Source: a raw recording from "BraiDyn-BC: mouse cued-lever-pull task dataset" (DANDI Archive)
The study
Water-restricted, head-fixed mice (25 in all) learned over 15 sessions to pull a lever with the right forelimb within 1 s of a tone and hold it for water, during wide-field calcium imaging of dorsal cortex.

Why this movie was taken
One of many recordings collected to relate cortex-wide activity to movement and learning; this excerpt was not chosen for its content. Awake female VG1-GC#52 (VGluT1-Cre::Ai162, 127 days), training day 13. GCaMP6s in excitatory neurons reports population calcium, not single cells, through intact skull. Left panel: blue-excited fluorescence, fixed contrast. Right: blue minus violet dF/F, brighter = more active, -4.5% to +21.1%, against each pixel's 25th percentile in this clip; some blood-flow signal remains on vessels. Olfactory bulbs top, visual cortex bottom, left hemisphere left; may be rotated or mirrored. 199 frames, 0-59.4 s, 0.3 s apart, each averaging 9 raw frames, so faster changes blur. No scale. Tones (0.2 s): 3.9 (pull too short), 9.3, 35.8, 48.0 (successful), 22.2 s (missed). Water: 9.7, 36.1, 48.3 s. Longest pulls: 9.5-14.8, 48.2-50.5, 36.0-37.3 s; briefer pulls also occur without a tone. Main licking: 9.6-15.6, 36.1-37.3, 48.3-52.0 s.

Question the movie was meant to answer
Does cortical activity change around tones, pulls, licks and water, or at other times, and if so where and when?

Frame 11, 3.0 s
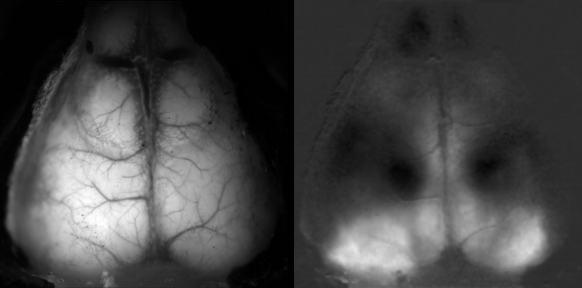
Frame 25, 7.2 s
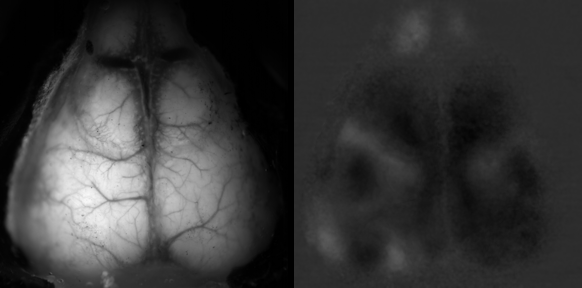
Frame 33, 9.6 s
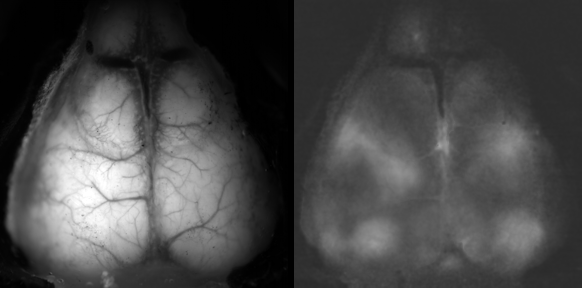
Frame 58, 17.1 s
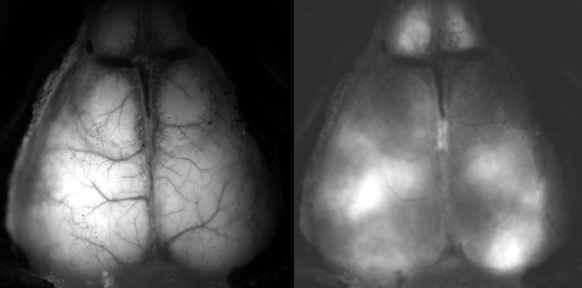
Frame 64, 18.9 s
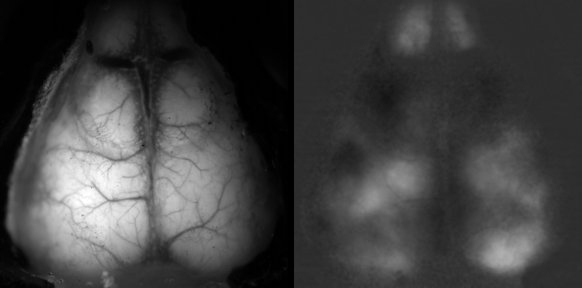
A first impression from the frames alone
Visual cortex ignites as a whole in a nearly still mouse and hands activity to the midline network. Seen: five bursts about 10-19% above baseline switch on within about 0.3-0.6 s with no tone, water, pull or lick at onset. They have straight areal borders, and vessels cross them as dark lines. Retrosplenial and often frontal areas follow while presumed limb cortex stays at or below baseline. Established: visual and retrosplenial cortex are reciprocally connected, and spontaneous cortex-wide events occur at rest. Inference: spontaneous synchrony, an eye movement or blink, an arousal dip, or an abnormal event of the GCaMP6 line could each start them. The background explains none of these.

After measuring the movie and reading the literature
Brief visual and midline bursts in awake mice
In a dark box, visual cortex on both sides of an awake mouse's brain lights up for about 0.6 s, usually together with the midline cortex (30 of 32 bursts in six clips from three mice) and mostly with no recorded event at onset (28 of 32); what triggers this was not tested.

What cannot be settled here comes first. The movies carry no eye video, no electrode and only 3.3 frames per second, so the trigger of these bursts, any 5-Hz rhythm, and true order within 0.3 s are untested.

What is seen is firm. Five times in a minute both visual cortices of this mouse brighten by 13-16% within one to three frames and fade within about 0.4-0.8 s. None of the five onsets has a logged tone, drop, pull or lick. Retrosplenial cortex rises in five of five, in the same frame or the next. Limb cortex is below baseline in four of five.

The same detector finds 32 bursts in six of six clips, three mice, one line, including three at rest before training. Onset is free of logged events in 28 of 32, more than shifted times give (21.0, p=0.005). Retrosplenial cortex rises in 30 of 32 against 11 at random times. Frontal cortex rises in only 21.

Several measurements narrow the reading. Limb quiet is partly imposed by the detector. Dropping that demand leaves 60 fast visual rises whose limb change is continuous, and low limb activity is only slightly in excess (35 of 60, p=0.098). So a separate class is not shown. The tie to low body movement is weak against matched frames and absent in two clips. 'Hands over' is too strong: 12 of 32 retrosplenial peaks share the visual frame and 2 come earlier. A pre-tone tendency appears in one mouse only.

Could processing have made it? The bursts are present in the uncorrected blue images, neighbouring cortex does not jump, and image shift is at most 0.06 pixel. Nine-frame averaging cannot create a 10-19% regional rise, but it hides rhythm and order and blurs widths. The 25th-percentile baseline sets the sign of small limb values, so 'below baseline' is relative. One-minute excerpts limit rates; the excerpt was not chosen for content.

The nearest paper opened is PMC12894671: spontaneous V1 bouts at 5 Hz lasting about half a second, sharing with retrosplenial cortex. Our rate is higher and frontal cortex joins, so the match is incomplete. The main rival is eye movement, since V1 responds to saccades without the retina. Epileptiform discharge is unlikely by location and the authors' statement.

The decisive test is available in the archive: align bursts to the 100 Hz eye video and search the 30 Hz imaging for 4-5 Hz cycles. The parts of the source paper I could read do not report these bursts. I judge them real and repeatable, of a kind already known, with cause unknown.

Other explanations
1. Saccade or other eye movement, about 25%. For: V1 responds with both retinas silenced; 3.1 saccades per minute in head-fixed mice. Against: published responses are direction-specific single neurons, whereas both visual cortices light up here. Untested: eye video is not in the movies.
2. Blink or leaked light, about 7%. Dark box, light shield, infrared lamps argue against; steady leak plus a blink is not excluded.
3. Ripple-linked change (within the internal group). Awake-ripple retrosplenial voltage falls and its glutamate rises least and latest, a poor fit. Untested.
4. Epileptiform event, about 3%. For: brief, >10%, bilateral. Against: usual site is antero-lateral, and the authors report no aberrant short, large activity. Untested by electrode.
5. Tone or pull anticipation, or unlogged face movement, about 5%. Pre-tone clustering p=0.035 and 0.025 in both VG1-GC#54 clips, p=0.23-0.47 in the other three task clips (uncorrected); 3 bursts occur at rest without tones.
6. Blood flow, motion or subtraction artefact: not supported.

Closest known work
PMC12894671 (opened) is nearest. Same: spontaneous V1 bouts of about 0.5 s in awake head-fixed mice, with retrosplenial co-occurrence. Differs: voltage imaging resolving 5 Hz, blank screen, no motor involvement. Left as new: only a calcium view in a dark box with counts over three mice, frontal rise in 21 of 32.
PMC9534749 (opened): non-retinal saccade responses in V1 neurons; eye movement measured.
PMC9876570 (opened): cortex around awake ripples; retrosplenial sign and timing differ.
PMC5604087 (opened): epileptiform flashes; different usual place; Ai162 not in the rows seen.
PMC9671502 (opened): slow cortical activity before self-initiated pulls.
PMC11136495 (opened): spontaneous motifs tied to movement and arousal; no such burst in passages read.
Abstracts only: PMC7096182, PMC10506534, PMC11209646, PMC5883328.

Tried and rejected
Separate class of event: not supported; limb change over 60 unselected rises is continuous and limb-low excess is p=0.098.
Hand-over to frontal cortex as a rule: 21 of 32 rise, and frontal leads or ties in the cross-correlation of the clips.
Hand-over to retrosplenial as an ordered step: 12 of 32 peak in the same frame and 2 earlier.
Specific tie to stillness: weak against matched null.
Pre-tone timing: one mouse only.
Artefacts: not supported.
Time-reversed traces give 3-9 detections per clip, so the detector tests selectivity, not direction.
Ten word-matched searches found no calcium report of this burst; that is not proof of absence.

